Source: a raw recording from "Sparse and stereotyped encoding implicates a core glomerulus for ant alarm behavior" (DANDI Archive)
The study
The authors express the calcium indicator GCaMP6s in olfactory sensory neurons of transgenic clonal raider ants (Ooceraea biroi) and image the antennal lobe, the brain's first smell centre, in living ants. They ask how alarm pheromones are represented across its glomeruli, and how alike this is between individuals.

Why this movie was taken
It is one of many recordings with alarm pheromones, general odorants or paraffin oil (negative control); it was not chosen for what it shows and may be uneventful. A worker aged 98-104 days received the alarm pheromone 4-methyl-3-heptanol (12%) from 2.3 to 7.3 s. Right antennal lobe by two-photon microscopy; up is lateral, right is anterior, though the picture may be rotated or mirrored. 40 volumes, about 1.2 s apart, 0 to 47.18 s; 0.385 µm per pixel. Left: GCaMP6s fluorescence in sensory axons (brighter when calcium rises), maximum projection of 8 of 33 planes (depths 35-140 µm), dim planes brightened. Right: largest dF/F among those planes against the first two volumes, black 0% or less, white +162%; falls are not shown. Sideways movement was corrected plane by plane, but not depth drift or bleaching; movement can cause speckle, patches or bright edges. Projection hides depth.

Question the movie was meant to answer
Does calcium change in the antennal lobe around the odour, and if so where, when and for how long?

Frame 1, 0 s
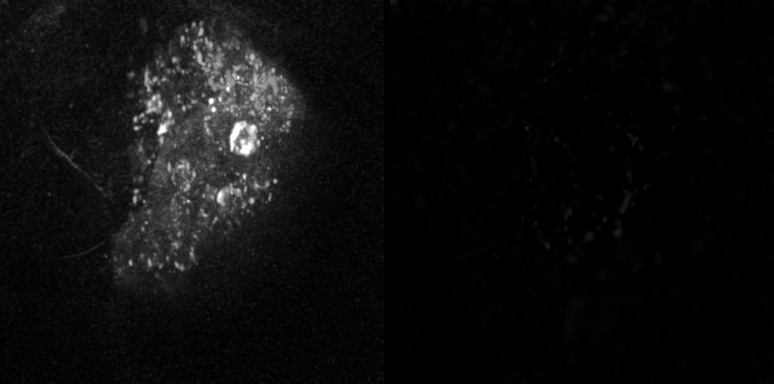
The antennal lobe is at rest, before any odour: its sensory axon terminals already carry uneven GCaMP6s fluorescence, but no calcium rise stands out. In insects generally, each olfactory sensory neuron in the antenna uses one main odorant receptor, and axons sharing a receptor converge on the same glomerulus. Clonal raider ants have roughly 500 glomeruli. Odour binding opens receptor-Orco channels, spikes travel down the antennal nerve, and calcium entering the terminals triggers transmitter release onto projection neurons and local interneurons. Those partners are unlabelled, so this movie reports only the lobe's sensory input.

The axons fill the lobe with dense speckles and patches, probably clustered terminals and axon bundles within glomeruli stacked in depth. One compact, ring-like structure far outshines its neighbours; it could be a glomerulus with densely packed or strongly expressing axons, or with high resting calcium, and brightness alone cannot separate these. The dF/F map is almost black, as it must be while this volume forms part of its own baseline; its faint flecks probably reflect noise or slight movement.

From 2.3 s, 4-methyl-3-heptanol will test whether this alarm pheromone recruits a few glomeruli or many, and how long their calcium stays raised.

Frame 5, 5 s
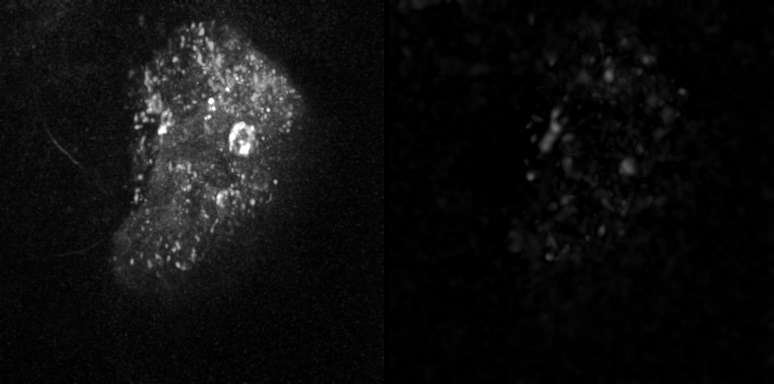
Two small groups of sensory axon terminals brighten around odour arrival, but only one of them waits for the odour. A compact, glomerulus-sized spot beside the bright ring stands out in the dF/F map at about 2 s, strengthens by 4 s and then holds. In fluorescence, however, its terminals had already brightened by 1 s, before delivery began at 2.3 s, and small beads there come into view that were not visible at 0 s. That early start points to spontaneous activity or a change of sampled depth, not to 4-methyl-3-heptanol.

An elongated patch of terminals along the dark cleft, at the opposite edge of the lobe, shows no such early rise. It appears in the first volume after the odour begins, brightens more slowly and is still climbing at 5 s. If this is a real response, the odour is opening receptor channels in very few receptor classes, as expected from other clonal raider ants, where only a small fraction of glomeruli answer alarm pheromones [PMC11265976].

The tissue is also shifting in depth: the thin fibre outside the lobe fades and fine speckle spreads through the map, so the patch, lying along bright terminals, could partly be movement. The ring itself shows no clear rise.

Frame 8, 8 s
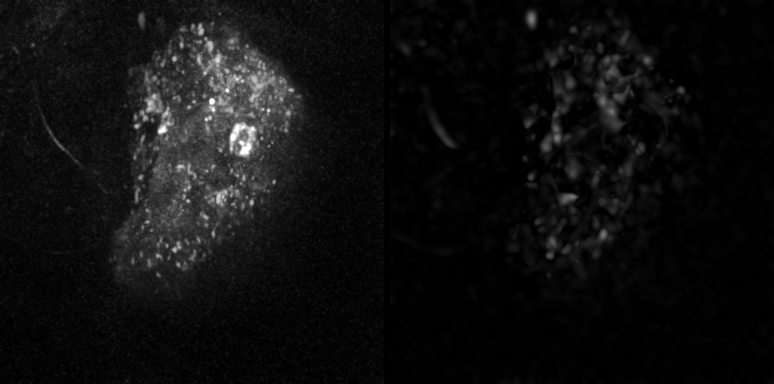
The small spot beside the bright ring loses about half of its dF/F signal between 5 and 6 s, while 4-methyl-3-heptanol is still flowing, and does not regain it. Terminals that were already brightening before the odour and fade during it are poor evidence of receptor-driven firing; slight tissue movement would do the same.

The elongated patch along the cleft is now the better candidate, but it does not climb smoothly. It dips at 6 s, is strongest at 7 s, then breaks up and dims by roughly a third at 8 s, just after odour offset; a small round spot further along the same edge dips and recovers on the same volumes. The overall rise during the odour suits a response, whereas these shared steps between separate terminals suit moving tissue.

From 7 to 8 s, mottled rises spread through the lobe, strongest in a patch between the ring and the lobe's tip. Broad late recruitment of receptor classes is unlikely to explain this: the fibre and a small body outside the lobe brighten together with it, pointing to depth drift.

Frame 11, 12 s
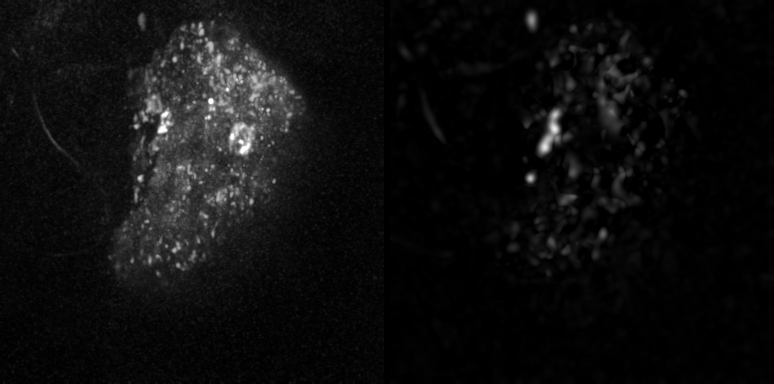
Sensory axon terminals along the lobe edge opposite the bright ring, the same ones that began to brighten as 4-methyl-3-heptanol arrived, show their strongest signal so far only after it has stopped. From 8 to 12 s, the beaded streak there strengthens step by step into two or three joined, glomerulus-sized lumps high on the dF/F scale, and the small round spot further along the same edge rises with it. The terminals beside the dark cleft also brighten in the fluorescence view. The dimming at 8 s was therefore a brief interruption, not the end of an odour response.

If calcium is rising, lingering odour, slow receptor deactivation or release from inhibition could sustain firing in a few receptor classes. The delay alone does not rule this out: a companion study measured peak responses in volumes 9 to 14 of similar recordings [PMC11265976], which would be about 10 to 16 s here if timed alike. Movement is at least as likely: bright terminals sliding into a dark gap would give large false rises, the ring changes appearance, and the fibre outside the lobe shifts and fades. Elsewhere the mottling shows no comparable rise, giving no evidence of lobe-wide recruitment.

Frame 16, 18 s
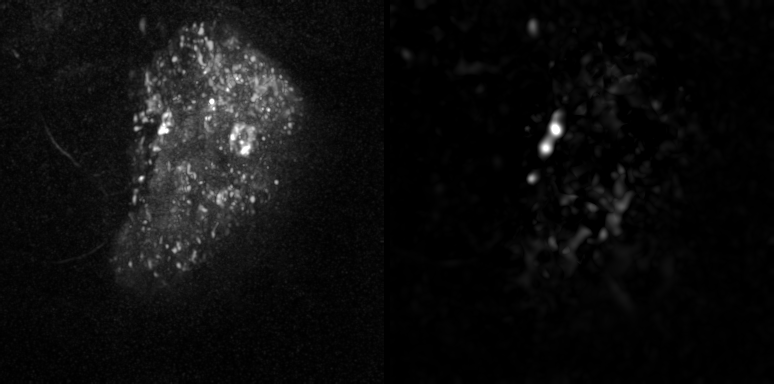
Sensory axon terminals beside the dark cleft still give the strongest signal, reaching the top of the dF/F scale at 17 s, nearly ten seconds after 4-methyl-3-heptanol stopped. The same two or three joined lumps stay in place but do not climb steadily. The lower lump and the separate round spot along the edge dim at 13 s, recover by 15 s, dip at 16 s, rise at 17 s and dip again at 18 s; the upper lump makes smaller steps in the same order. Ongoing firing driven by lingering odour could keep calcium high, but it would not easily make separate groups of terminals falter and recover together on alternate volumes. A rhythmic movement of the tissue explains that better, superimposed on a slower rise that could be calcium or drift. The fluorescent patch across the cleft also breaks up and fades, so some terminals are probably moving into focus or into the gap.

Mottling near the lobe's tip fades, while faint, branching rises appear in the lower lobe around 18 s. Their irregular shapes and late onset also suggest shifting tissue, giving no clear evidence of newly recruited glomeruli.

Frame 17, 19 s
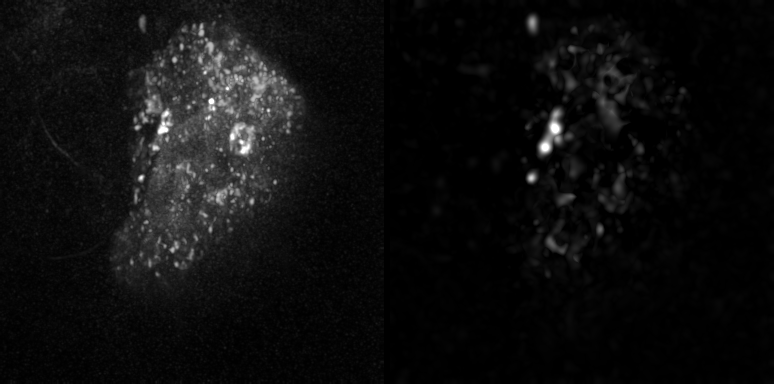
The sensory axons show no new response that can be credited to 4-methyl-3-heptanol, which stopped nearly twelve seconds ago; the whole lobe has more likely shifted in depth within a single volume. Faint, irregular rises appear almost at once across the upper lobe, including an elongated patch between the cleft and the ring, while the branching rises lower down break up and change shape. Activated glomeruli should keep their place and outline as calcium builds and clears. Here the small body outside the lobe brightens too, the nearby fibre fades, and the ring looks more evenly closed, as if a different level of it were being sampled.

The terminals beside the cleft stay at the top of the dF/F scale, so any further rise there is hidden. Small lumps now flank them, and the separate round spot brightens by almost half, the next upswing in its alternation between volumes. Prolonged calcium entry in these few terminals remains possible, but their change alongside the wider shift again favours movement.

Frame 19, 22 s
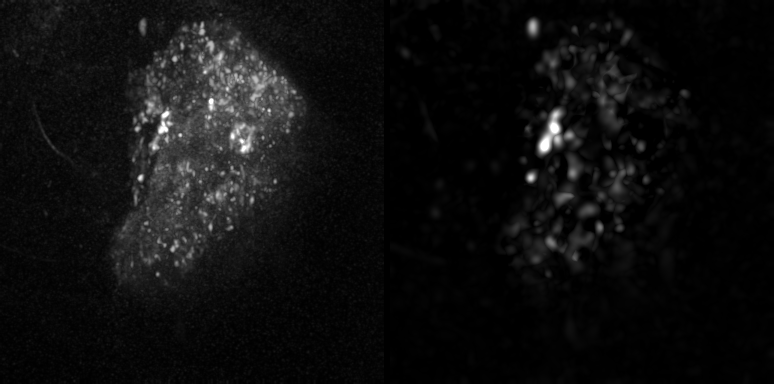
The lobe's sensory axons probably continue to move through the imaged depths rather than join a late odour response, now nearly fifteen seconds after 4-methyl-3-heptanol stopped. Weak dF/F rises multiply over about two volumes, mainly in the lower lobe, where many small separate patches replace the branching ones. The thin fibre outside the lobe, which had faded, sharpens and now appears in the map itself, while the bright ring becomes broken and dimmer. Receptor-driven firing would not readily explain all three together, although a weak, broad calcium rise under the movement cannot be excluded.

The terminals beside the cleft remain at the top of the scale, the lumps on their inner side strengthen slightly, and the round spot barely changes. The elongated patch between cleft and ring also keeps its place, so my last note leaned too heavily on stability: tissue that settles at a new depth can also leave lasting, fixed patches.

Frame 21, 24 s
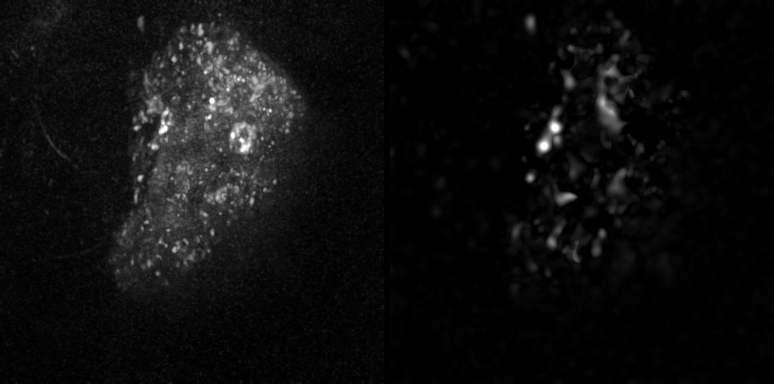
The sensory axons have probably shifted in depth again, rather than ended or begun an odour response nearly seventeen seconds after 4-methyl-3-heptanol stopped. Little changes until 23 s beyond a weakening of the scattered lower-lobe rises; then, within one volume, signals change in opposite directions. The joined terminals beside the cleft shrink to two bright cores as their upper lump fades, and the round spot dims. The elongated patch between cleft and ring strengthens sharply, as does a wedge-shaped patch lower down. Meanwhile the bright ring closes and brightens, and the body and fibre outside the lobe dim.

The elongated patch first appeared when the ring looked closed at 19 s, so its strength may follow which level is sampled rather than receptor-driven firing. My suggestion that the tissue had settled at a new depth now looks wrong. Falling calcium in the cleft terminals remains possible, but their fading alongside structures outside the lobe makes it hard to separate from movement.

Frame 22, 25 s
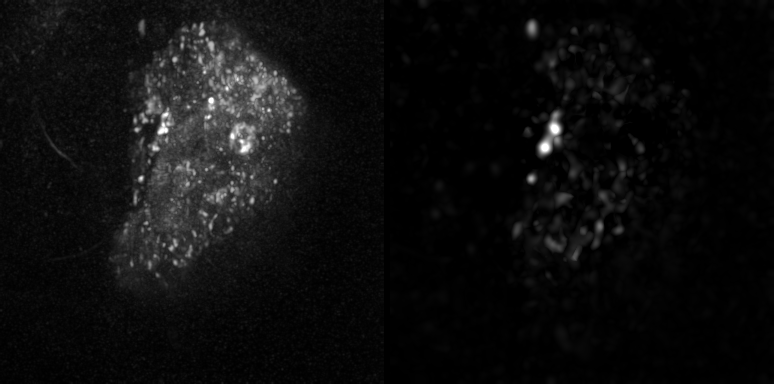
The sensory axons have probably slipped back from a brief displacement, so the patches that flared at 24 s were not late odour responses. Within one volume, the elongated patch between cleft and ring almost vanishes and the wedge lower down dims. GCaMP6s usually releases calcium too slowly for a strong signal to clear this completely in about 1.2 s. Meanwhile the body outside the lobe brightens in the map, the nearby fibre sharpens and the ring dims, reversing the previous step. Weak, irregular rises remain scattered in the lower lobe.

The terminals beside the cleft behave differently: both cores keep their place and stay at the top of the scale, while their faint upper lump and the round spot recover slightly. Surviving this jump modestly strengthens the case for sustained calcium there, nearly eighteen seconds after 4-methyl-3-heptanol stopped. However, a lasting shift of bright terminals into the dark gap would look the same, and their slight recovery alongside the outside body still suggests movement.

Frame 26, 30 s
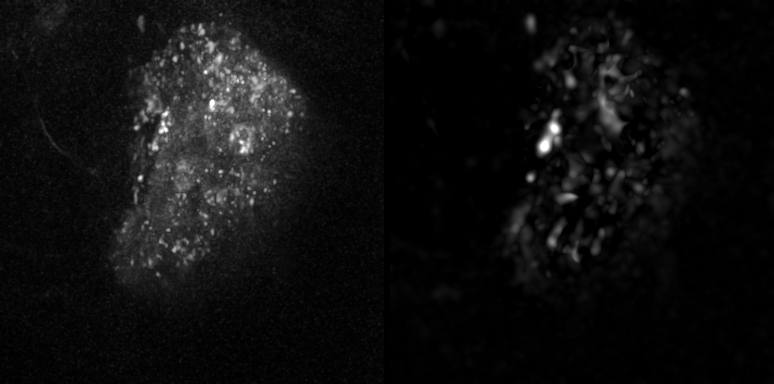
The lobe's sensory axons still show no clear new odour response, twenty-three seconds after 4-methyl-3-heptanol stopped; displacement probably continues. The elongated patch between cleft and ring returns, faint at 27 to 28 s, then stronger over 29 and 30 s, with forked extensions toward the lobe's tip. Slower return in a fixed place could mean rising calcium in those terminals. However, the body outside the lobe vanishes from the map by 28 s and reappears with the patch at 29 s, while small patches multiply lower down and a haze spreads along the lobe's margins, so movement fits better.

At 28 s the ring is bright and closed but the patch is faint, and at 30 s the reverse holds, so my earlier idea that the patch follows the closed-ring level looks wrong.

The terminals beside the cleft keep both cores near the top of the scale throughout, even when the outside body disappears. Sustained calcium there remains possible, but so does a lasting shift of bright terminals into the gap.

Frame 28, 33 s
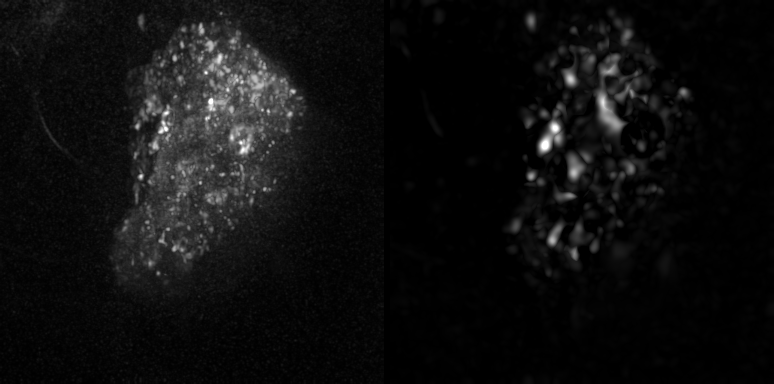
The lobe's sensory axons are probably sliding further through the imaged depths rather than mounting a late response, now over 25 seconds after 4-methyl-3-heptanol stopped. The elongated patch between cleft and ring strengthens over 31 to 33 s, and so does a wedge of terminals below the cleft cores. Steady growth in fixed places over several volumes could reflect rising calcium. But the haze along the lobe's margins, still present at 31 s, is largely gone at 33 s, and the fibre outside the lobe enters the map, so tissue displacement remains likelier.

At 33 s a round, glomerulus-sized zone around the ring stands out almost black, with the elongated patch ending at its border. Its terminals are mostly at or below baseline, which could mean reduced calcium entry, or that brighter axons have left these planes while neighbours moved in; hidden falls prevent a choice.

The two cleft cores stay in place near the top of the scale, so their ambiguity is unchanged.

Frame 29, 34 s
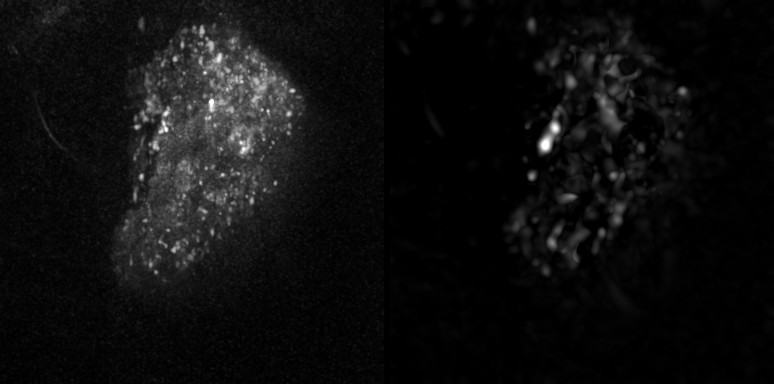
The lobe's sensory axons have probably jumped in depth again, nearly 27 seconds after 4-methyl-3-heptanol stopped. Within one volume the wedge below the cleft cores almost disappears and the elongated patch between cleft and ring dims markedly, while a small chain of lumps strengthens in the lower lobe. GCaMP6s normally loses calcium too slowly to erase the wedge this fast, so its steady growth to 33 s now looks much less like rising calcium. The bright ring also loses its closed outline, consistent with a different level being sampled. The zone around it stays mostly dark in the map, though its border is less sharp.

Both cleft cores stay at the top of the scale and the round spot along that edge holds, although the lump on the cores' inner side fades. Persistent calcium in these few terminals therefore remains possible. However, the neighbouring cleft looks darker and more open, so terminals lastingly displaced along its edge could equally keep the signal high.

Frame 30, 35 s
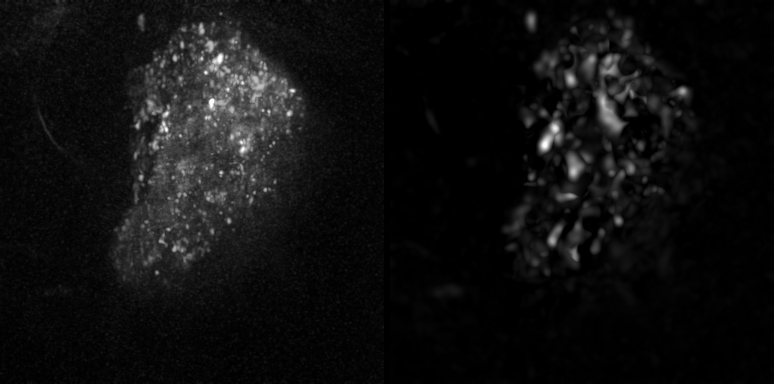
The lobe's sensory axons have probably swung back towards their 33 s position, nearly 28 seconds after 4-methyl-3-heptanol stopped. Within one volume, the wedge below the cleft cores returns and the elongated patch between cleft and ring strengthens, while the chain of lumps in the lower lobe weakens. GCaMP6s can brighten this quickly, but calcium entry would have to restart in the same terminals straight after an implausibly fast fall, so repeated displacement explains the sequence better.

The cleft terminals change in the opposite direction: the round spot dims sharply and the lower core shrinks, though both cores remain bright. A similar exchange occurred at 24 s, when the patch and a different wedge, further down the lobe, rose as cores and spot faded. Inhibition between glomeruli could in principle produce such opposition, but the body outside the lobe also shifts slightly, favouring tissue moving between recurring positions. The cores' apparent resistance to movement, which I counted towards sustained calcium at 25 s, is therefore weaker evidence.

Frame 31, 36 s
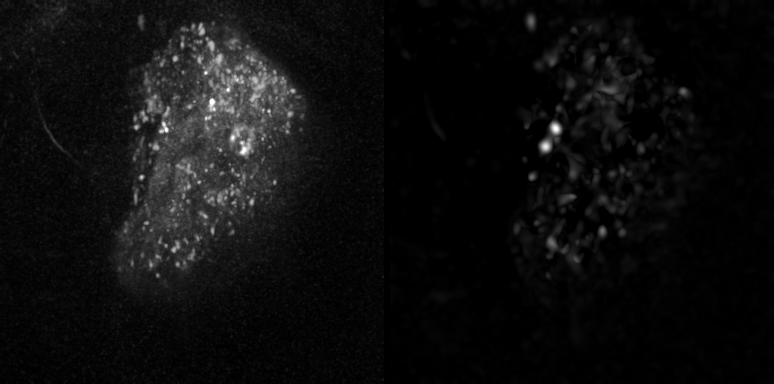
The lobe's sensory axons have probably moved back towards a position closer to baseline, nearly 29 seconds after 4-methyl-3-heptanol stopped. Within one volume, the elongated patch between cleft and ring collapses to a faint remnant, the wedge below the cleft cores dims strongly, and the weak rises across most of the lobe fade together. Calcium clearance, as GCaMP6s reports it, would rarely be this fast and this widespread, so these patches were most likely displaced terminals. The fibre outside the lobe also lengthens into view.

The ring closes as the wedge fades, whereas at 34 s it opened as the wedge faded, so its outline is not a dependable guide to depth.

Both cleft cores stay near the top of the scale, now as two compact, rounded spots, and the round spot along that edge returns. With the surrounding mottling reduced, sustained calcium in these few terminals is somewhat more plausible. However, the cores and spot again oppose the wedge and patch, so lasting displacement beside the cleft remains a serious alternative.

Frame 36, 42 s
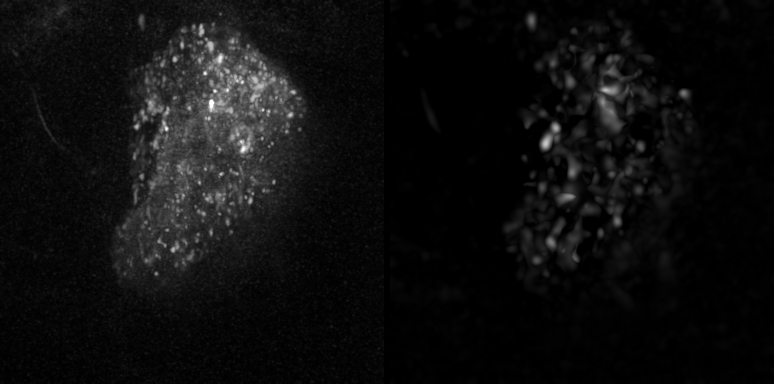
The lobe's sensory axons are probably being rocked by a rhythmic movement, now 31 to 35 seconds after 4-methyl-3-heptanol stopped. The elongated patch between cleft and ring is strong at 38, 40 and 42 s but faint at 39 and 41 s, and weaker rises across the lobe largely swell and fade with it. This continues the swings at 33 to 36 s, which also followed alternate volumes. GCaMP6s clears too slowly for such deep, repeated swings to be calcium alone. Muscle contraction or haemolymph pumping could drive this; one volume per 1.2 s cannot reveal the true period.

Through these swings the two cleft cores stay in place but lose strength: both are below their 36 s brightness at 41 s, and the upper core is clearly dim by 42 s, as is the round spot. Declining calcium is possible, but so are bleaching or slow drift. The lower core partly brightens with the patch at 40 and 42 s, so the opposition I described at 35 and 36 s is not a consistent rule.

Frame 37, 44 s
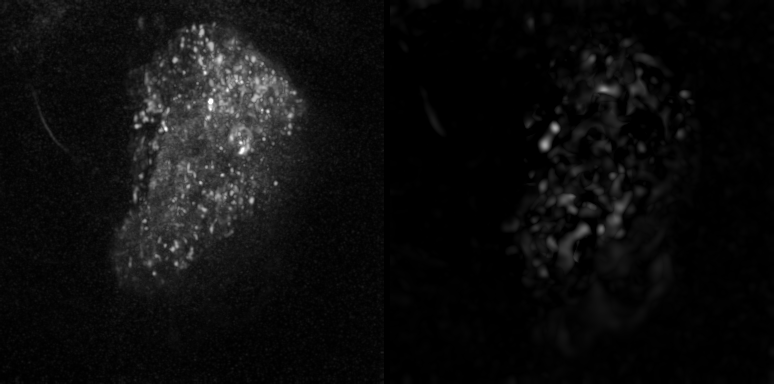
The lobe's sensory axons have probably swung through another step of the same rocking movement, about 36 seconds after 4-methyl-3-heptanol stopped. In one volume, the elongated patch between cleft and ring and the wedge below the cleft cores fade strongly, extending the alternation seen from 33 s. The body outside the lobe leaves the map with them, while a chain of lumps strengthens in the lower lobe and faint haze appears beyond its margin, where no sensory terminals are evident. That exchange fits displaced tissue better than one set of glomeruli clearing calcium while another is recruited.

The terminals around the ring again lie mostly at or below baseline, although the ring itself looks more closed.

The cleft cores survive as two compact spots of similar strength, the lower one dimmer than at 42 s. Their gradual weakening is compatible with slowly falling calcium, but bleaching or drift could produce it too.

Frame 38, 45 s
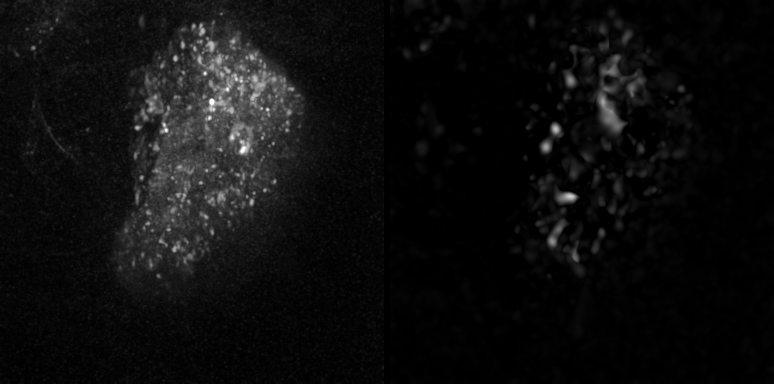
The lobe's sensory axons have probably swung back on the next step of the rocking movement, more than 37 seconds after 4-methyl-3-heptanol stopped. In one volume, the elongated patch between cleft and ring and the lower of the two wedges, well below the cleft cores, return in their old places, while the wedge nearer the cores stays dim and the chain of lumps and the haze beyond the lower margin fade. Outside the lobe, a cluster of small bright spots comes into view and enters the map, and the fibre largely leaves it. Structures beyond the glomeruli changing on the same step fit displaced tissue much better than odour receptors firing again. The patch has now been strong on alternate volumes since 33 s, so the movement may be faster than this sampling can follow.

The two cleft cores keep their place and peak strength through this swing, but the lower one shrinks. Their signal is therefore less tied to the rocking than the patch and lower wedge, though not free of it, which leaves either lingering calcium or a lasting displacement beside the cleft.

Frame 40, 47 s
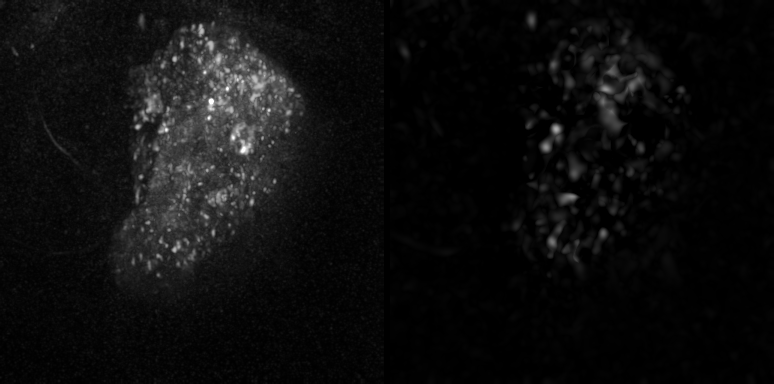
The lobe's sensory axons have probably made one more cycle of the same rocking movement, smaller this time, as recording ends nearly 40 seconds after 4-methyl-3-heptanol stopped. The elongated patch between cleft and ring and the lower wedge fade at 46 s and return at 47 s, both weaker than at 45 s. The cluster of spots outside the lobe fades, while a small body beyond its tip enters the map and stays, again pointing to displaced tissue.

The lower cleft core strengthens slightly at 46 s and both cores weaken at 47 s, so they are not wholly independent of the rocking, but they keep their place and never disappear. The round spot along the same edge has fallen close to baseline.

Overall, the movie gives no secure odour response. The cleft terminals remain the most durable candidate: they began to rise as the odour arrived, reached the top of the dF/F scale by 17 s, where their true peak is hidden until about 31 s, and have not returned to baseline. Slowly clearing calcium could explain that; lasting displacement beside the cleft explains it about as well, because the body outside the lobe, which is not a glomerulus, also brightened until about 22 s and then faded.

